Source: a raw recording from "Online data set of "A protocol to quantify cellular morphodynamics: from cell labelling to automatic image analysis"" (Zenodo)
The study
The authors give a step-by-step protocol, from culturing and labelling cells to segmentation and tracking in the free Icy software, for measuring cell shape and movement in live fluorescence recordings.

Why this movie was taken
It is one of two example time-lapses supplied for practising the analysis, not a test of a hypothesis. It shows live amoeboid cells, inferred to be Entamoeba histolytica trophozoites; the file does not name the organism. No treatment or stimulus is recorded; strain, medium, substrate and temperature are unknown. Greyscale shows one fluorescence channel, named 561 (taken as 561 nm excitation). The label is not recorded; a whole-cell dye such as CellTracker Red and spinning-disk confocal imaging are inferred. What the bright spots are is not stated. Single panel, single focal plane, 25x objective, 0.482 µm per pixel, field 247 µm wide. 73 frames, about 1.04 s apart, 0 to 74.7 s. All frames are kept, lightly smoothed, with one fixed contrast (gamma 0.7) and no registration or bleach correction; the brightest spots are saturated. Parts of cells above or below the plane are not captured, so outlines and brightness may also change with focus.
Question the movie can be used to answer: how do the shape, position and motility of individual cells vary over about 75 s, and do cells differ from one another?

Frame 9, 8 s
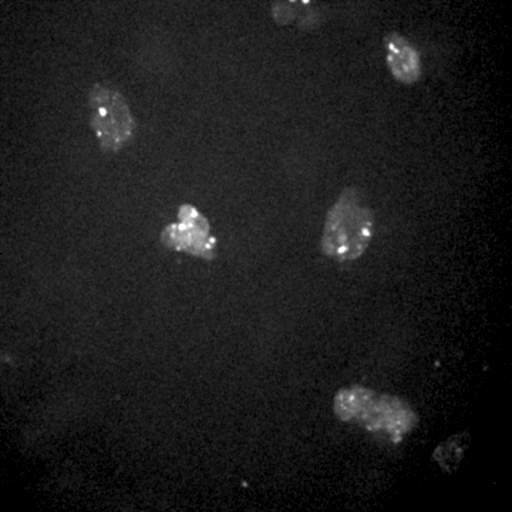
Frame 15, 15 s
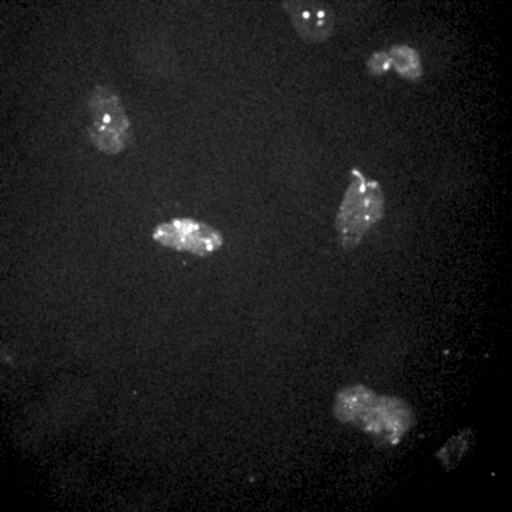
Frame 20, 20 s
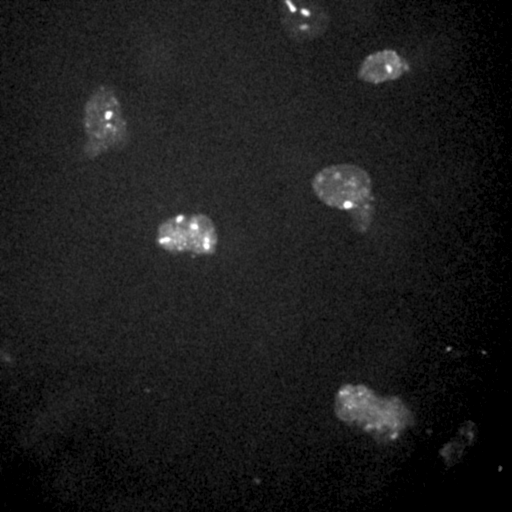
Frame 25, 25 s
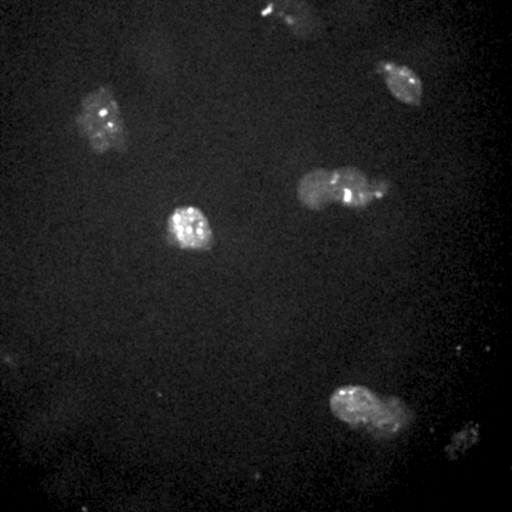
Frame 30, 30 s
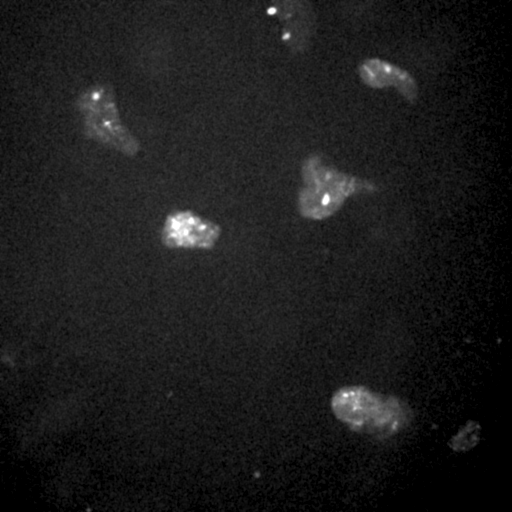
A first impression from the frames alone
Blebs alternate between two ends, making a zigzag rather than random reversals. Seen: lobes open alternately toward the left or upper left and toward the lower or right side: down at about 6 s, left 13–15, down 23, left 28–29, down 35, upper left 40, down 50, left 55–56, down 60–62, left 67, down 73. That is eleven in strict alternation, averaging roughly 7 s apart. The net shift of about 40 µm lies down and left, between the two directions. Inference: the drained old front, refilled before its cortex fully matures, may be the weakest site for the next bleb, giving a two-pole oscillator. The alternation would then be a zigzag with a net direction, so the reversals are not purely wasted movement.

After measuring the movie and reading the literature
One amoeba zigzags by alternating between two sides
One small amoeba, out of eight measured, pushed out eleven large bulges in 75 seconds that strictly alternated between two directions, so that it swung to and fro yet gained a little ground at every step.

One cell of the nine tracked in two movies, the small one at top right, alternates its large lobes strictly; none of the other eight does. Two of these made no large lobes, leaving six with lobes to compare. In those cells the handedness of successive turns alternates at chance (13/29 or 23/44 by cut-off). No rule for the species or dataset follows.

What the cell does is clear. Viewing every frame and linking newly covered pixels with no direction rule both give eleven large lobes, alternating between down or down-right and left or upper-left about every 7 s. Lobes of at least 15% of the cell's area give the same count and order at five segmentation thresholds. Smaller cut-offs add one to three same-side pulses, at about frames 40 and 46, which look like late surges of the lobe just made. By the first reader's own refutation rule these count against strictness for small events.

The sites are not opposite ends. Turns measure 79-160 degrees, 127 on average, and their handedness alternates 9/9. The cell therefore does not merely rock: each step gains ground along the net path, wherever steps are cut, for 40 um net out of 116 um walked. Random-handed turns of the same sizes reach this net in 0.27% of trials. Because the cell was picked after seeing the movie, the corrected chance is nearer 1-3% (inference).

The proposed mechanism, reopening of the drained old front, fits lobes 4-7, which re-cover 54-76% vacated ground against 12-15% by chance. It fails for the other six, at 4-25%. New lobes lean towards the emptied side, 51 degrees away on average, but only 4 of 10 lie within 45 degrees. Cortex strength, myosin and pressure cannot be read from this label; memory is inferred.

Could the recording have made it? Frames are complete, not averaged over time or repeated, and the cell's area is steady. Smoothing and gamma shift the outline, but five thresholds agree. It is a single plane at about 1 s for 75 s, so lobes above or below the plane, and longer behaviour, are missed; a short excerpt also favours a chance run.

The nearest known result opened is the Dictyostelium zigzag, 55-60 degrees with alternating handedness (PMC2668753). The reader's idea resembles the published excitable-cortex-with-memory model (PMC3310873). What is left is one wide-angle, fast example in a presumed Entamoeba, for which papers cite pseudorandom blebbing. The record reports nothing of this; its paper and the main Entamoeba bleb paper were not available. Blind scoring of many cells would decide.

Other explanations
1. Chance run in one cell chosen after the fact, with a refractory front and otherwise random sites. For: 1 cell only, and other cells at chance. Against: p = 0.0027 for net travel, 9/9 handedness; corrected p still about 0.01-0.03. About 25%.
2. First reader's two-pole oscillator, the drained pole reopening because its cortex is immature. For: lobes 4-7 re-cover 54-76% vacated ground against 12-15% by chance. Against: the other six 4-25%, about chance or below. About 12%.
3. External bias (local obstacle, slope, attractant) imposing two directions. Against: TL and Bot shift only about 6 um, others go elsewhere, and the down direction rotates about 50 degrees. A local obstacle cannot be excluded. About 10%.
4. Focus, drift or segmentation: five thresholds agree. About 2%.
5. Geometry: new lobes open at concave necks, as modelled for Dictyostelium (PMC5532237, abstract only). Not measured; could underlie the best explanation.

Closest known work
Nearest, opened by passages: PMC2668753, Dictyostelium pseudopods. Same: split pseudopods alternate right/left (about 3:1), giving a zigzag with net travel. Differs: about 55-60 degrees there, 79-160 here, with a rhythm of about 7 s and fast rounded lobes; its wide-angle de novo pseudopods show no left/right bias.
PMC3310873 (passages): excitable-cortex-with-memory model; recently active cortex stays more excitable, weaker cortex coupling and blebs are discussed. This is close to the first reader's mechanism, so that idea is not new. Differs: predicts handedness preference fading towards 180 degrees.
PMC7877599 (passages): about 20 s position memory plus longer rear inhibition in four organisms, Entamoeba not among those listed. Differs: polarised cells there rarely protrude from the rear.
PMC5569094 (passages): E. histolytica protrusion and pressure; no direction sequence in the passages read.
PMC11302856, PMC10217974 (passages): cite Maugis et al. 2010 for 'pseudorandom blebbing'; Maugis not found in PMC, not read.
PMC5010735 (abstract only): runs and bleb tumbles in zebrafish cells, a different alternation.
Left as new: one wide-angle example in a presumed Entamoeba.

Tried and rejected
Refilling of the drained front as a general rule: failed for 6 of 10 lobes. Shared handedness rule across cells: failed, 13/29 and 23/44; the middle right cell's alternation (last turns 61, -62, 62, -68, 71) covers only part of its record, 4/6 overall, so it is an anecdote. Strict alternation at every size: failed below the 10-15% cut-off. A direction-free frame-run detector merged lobes 5 and 6 at two thresholds and was replaced. The first track of the bright upper cell in movie 29 merged debris and was redone. Central and middle right cells were cut at frame 64, where their masks merge; the top-edge cell was left out as cut off. Two last searches (Entamoeba zigzag, Naegleria) were refused, so the novelty check is incomplete.

